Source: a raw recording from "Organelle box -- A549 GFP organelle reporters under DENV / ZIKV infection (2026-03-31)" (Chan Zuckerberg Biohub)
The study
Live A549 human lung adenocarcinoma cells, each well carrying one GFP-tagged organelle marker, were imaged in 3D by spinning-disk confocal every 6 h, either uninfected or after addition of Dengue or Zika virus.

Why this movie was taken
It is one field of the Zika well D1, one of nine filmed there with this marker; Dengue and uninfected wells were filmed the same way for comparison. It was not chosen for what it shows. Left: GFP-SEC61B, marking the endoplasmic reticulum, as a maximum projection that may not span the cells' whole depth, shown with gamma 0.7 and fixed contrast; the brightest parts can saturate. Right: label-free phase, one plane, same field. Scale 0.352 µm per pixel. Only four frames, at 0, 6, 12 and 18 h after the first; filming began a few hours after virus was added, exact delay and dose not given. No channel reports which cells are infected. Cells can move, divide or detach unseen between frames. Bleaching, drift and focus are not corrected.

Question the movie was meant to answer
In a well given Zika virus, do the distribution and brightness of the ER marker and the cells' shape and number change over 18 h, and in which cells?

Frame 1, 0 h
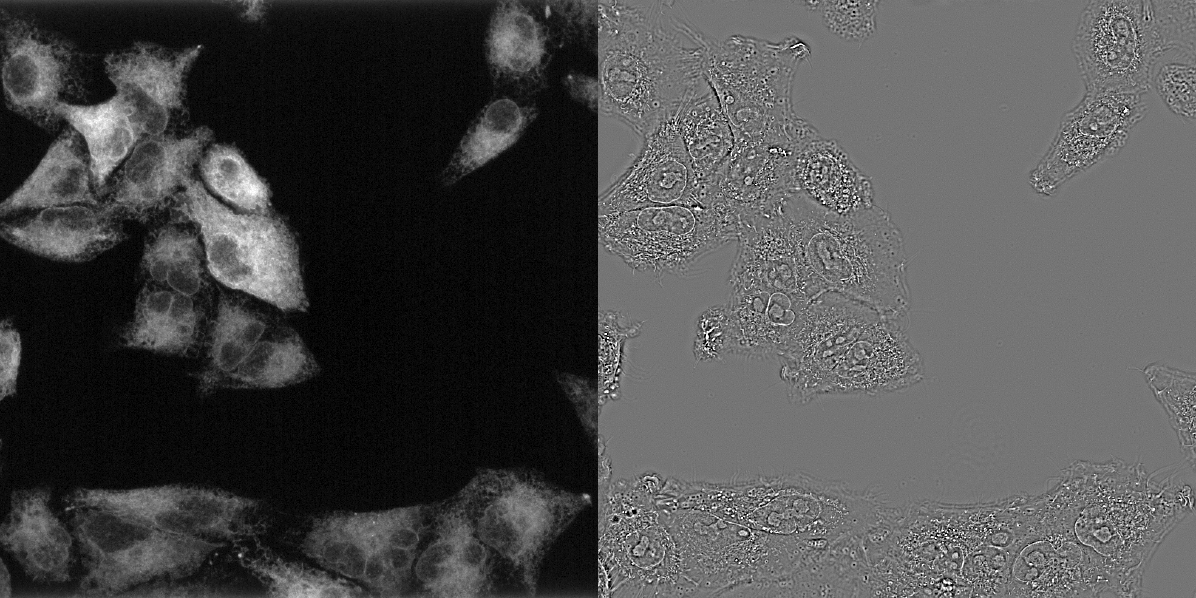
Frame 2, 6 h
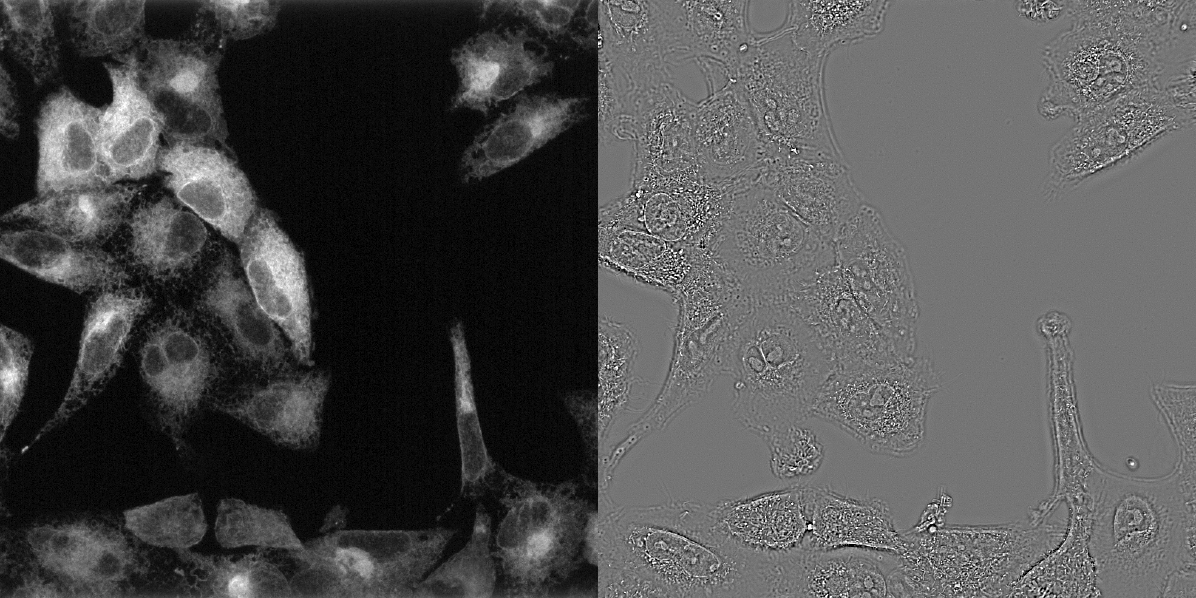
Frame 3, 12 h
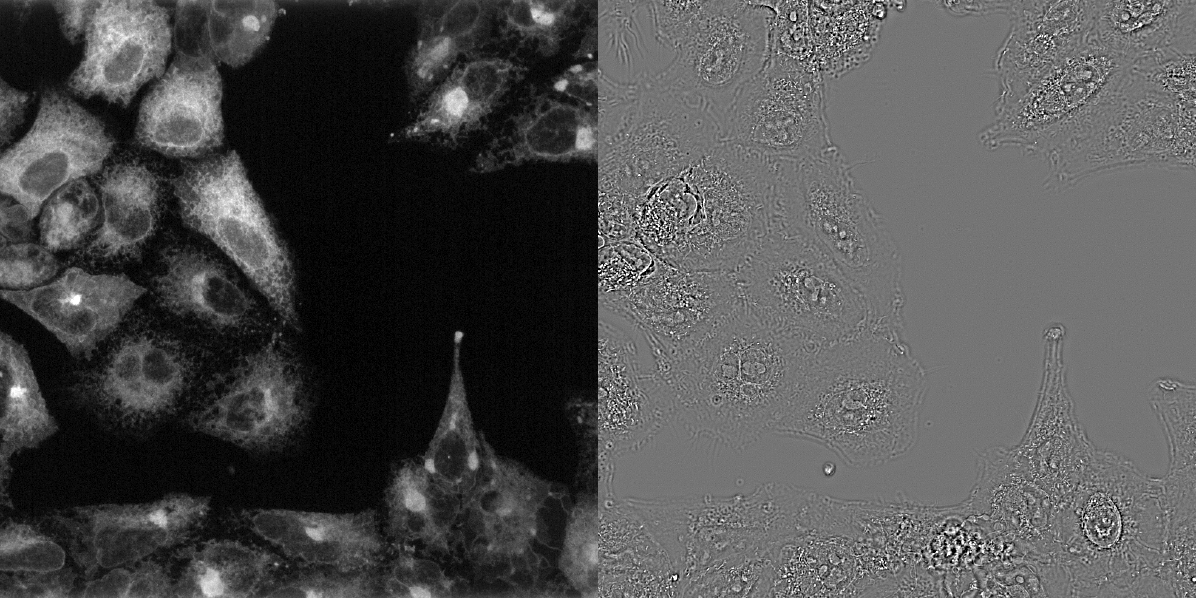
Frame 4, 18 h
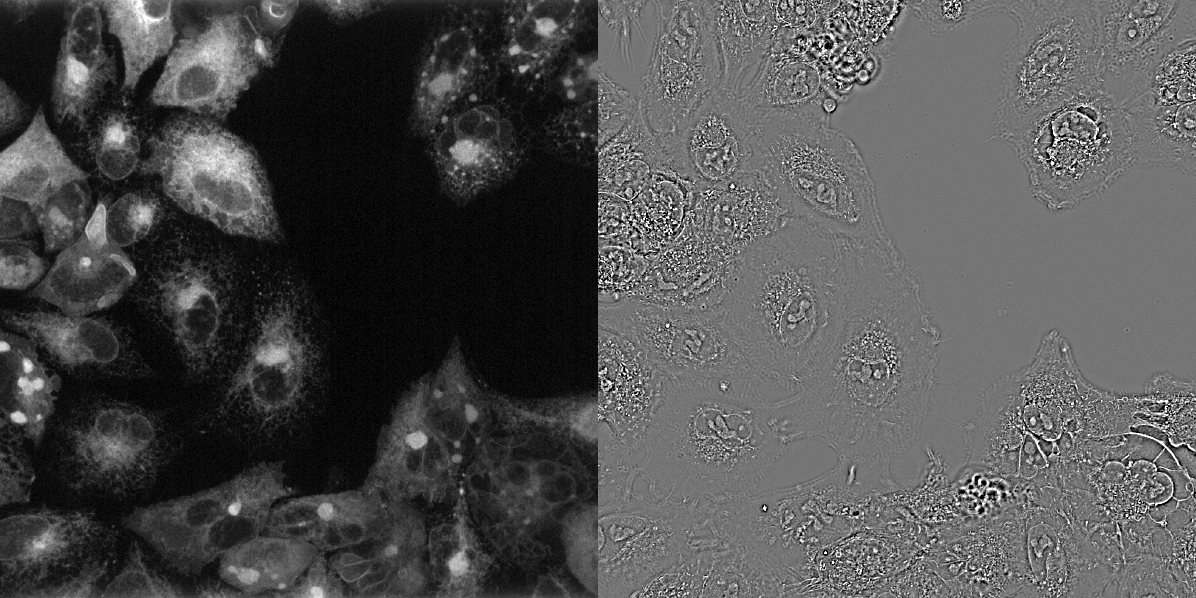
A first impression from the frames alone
Cells with a compact ER body lose the reticular texture of the rest of their SEC61B. Frames: at 12 h one left-island cell has a very bright body beside the nucleus, while its remaining cytoplasm is smooth and sharp-edged, unlike the lacy mesh of its neighbours. A probable continuation at 18 h and several lower-border cells look the same. Central responders differ, because they keep a mesh around a diffuse crescent. Inference: this may be a second state or later stage in which tubules become sheets, or in which some SEC61B is no longer in ER membrane. SEC61B is tail-anchored, so failed membrane insertion or cleavage of the tag could give smooth signal, although the dark nucleus argues against much small, free GFP. Thickness or focus could also blur the mesh.

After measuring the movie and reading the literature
Some Zika-well cells show smooth, not lacy, ER
In three fields of one well given Zika virus, some cells show an even glow of an ER marker instead of the usual lace, but only 7 of 24 spots picked as smooth at the last time point were smoother than every uninfected spot, and the cause is untested.

SEC61B normally draws the ER as lace thinning towards the cell edge, as in nearly every spread uninfected cell at 18 h. The finding says that cells with a compact ER body lose this lace. Three things speak against it as written. The named 12 h cell is no smoother than uninfected cytoplasm of the same brightness. Its field has no smooth excess at that time. And a compact body does not require loss of mesh: at least 4 ZIKV3 cells, and many Dengue cells, have both. The body-texture link was not scored per cell.

What remains is narrower. The named cell does lack a lacy margin, and smooth-looking cells appear in three of three Zika fields at 18 h. Of 24 discs picked as smooth there, 7 were below the lowest of 45 uninfected discs, 5 of them in one field; 1 of 24 lacy discs was. Without picking, low-texture area at 18 h was 3.8, 5.3 and 10.6% in the Zika fields, 2.7% in one Dengue field and 2.1% in both controls. The rise was steady in two of three Zika fields, and the highest field was already at 5.2% at the first frame. A dim, featureless cell there hardly changed in 18 h, so smoothness alone does not mark late infection. Dengue smooth discs were all within control range (0 of 9).

Two ZIKV1 cells, followed by eye, went from mesh to a perinuclear crescent, then smooth, then smooth with bright-rimmed bodies; their disc values are too noisy to confirm it. Those bodies match outlines in phase, so some reporter is probably on membrane. Nuclei stay dark in smooth cells, which does not favour small free GFP.

Could the data format produce this? In part. A maximum projection at 0.352 µm per pixel merges stacked tubules, resizing removes fine mesh and saturation hides the body's structure. Brightness matching only partly controls for thickness, and my edge-sharpness test failed.

I favour a late virus-associated ER change in a minority of cells (about 50%), over unresolved ordinary ER (25%), displaced reporter (15%) and unrelated cell or well effects (10%). Infection, sheets and sequence are inferred, all from one Zika well.

There is no source paper. Perinuclear ER concentration is known (PMC10754076), as are a dense tubular matrix (PMC7708840) and ER-derived vacuoles (PMC6971992). Only the loss of mesh outside the body could be new, and it is not established. Z-stacks with a lumenal marker, an infection stain, FRAP and a GFP blot would decide.

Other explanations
1. Ordinary ER hidden by thickness, projection or resolution (about 25%). For: the named 12 h cell matches dense uninfected cytoplasm; compact, probably post-mitotic cells look smooth in main at 6 h and in an uninfected well. Against: a Zika excess remains after brightness matching; envelopes and rims look sharp in smooth cells, but brightness is only a proxy for thickness and the edge-sharpness test failed.
2. Reporter partly off the membrane through failed insertion or cleavage (about 15%). For: the even fill of some ZIKV3 cells; flavivirus proteases can release a designed ER-anchored reporter (PMC9640912). Against: nuclei as dark as in meshed cells (8 smooth pairs), which does not favour small free GFP but does not exclude a larger cytosolic pool.
3. Unhealthy cells or reporter variation unrelated to virus, or a well effect (about 10%). For: the persistent dim cell and 5.2% at 0 h in ZIKV3; the isolated uniform heart-shaped cell; one Zika well. Against: increase from 0 to 18 h in 3 of 3 Zika fields, controls near 2%.

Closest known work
Nearest opened: PMC10754076 (passages): live SIM of Zika-infected cells; ER clusters grow, merge and converge by the nucleus, concentrating about 50% of ER. Same: the compact body. Different: another reporter (RR-mNeonGreen); no loss of mesh in the rest of the cell in the passages read.
PMC7708840 (opened): Sec61β-GFP in Zika-infected U87 cells, fixed at 48 h, STED. Same: dense perinuclear crescent, central ER volume reduced with Sec61β-GFP. Different: the dense region is a tubular matrix, mostly tubules with few sheets, which speaks against reading unresolved signal as sheets; no smooth second state in the passages read.
PMC6971992 (review, passages): ER-derived vacuoles and paraptosis-like death (citing Monel 2017, not opened), collapsed or zippered cisternae in Huh7. Same: possible counterparts of rim-lit bodies and sheet-like ER. Different: no SEC61B texture per cell.
PMC9640912 (passages): precedent for reporter cleavage only. PMC7381349 (passages): nothing on this found. PMC7508361, PMC9555206: not opened, listing only.
Left as possibly new: live loss of SEC61B mesh outside the body in some cells, not established here.

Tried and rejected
A fixed-threshold 16-px tile score was insensitive. GFP edge widths were erratic, so edge sharpness is only visual. Hand-picked discs used eye labels, which is circular, and some were misplaced on nuclei, edges or bodies; the unselected map avoids the labels, but its 2% threshold comes from the same two control fields. One script crashed on unmatched brightness. Rim-lit bodies and meshed cells with bodies were not systematically counted. Not run: per-cell scoring over all nine Zika fields; the remaining Zika, Dengue and uninfected fields were not opened.

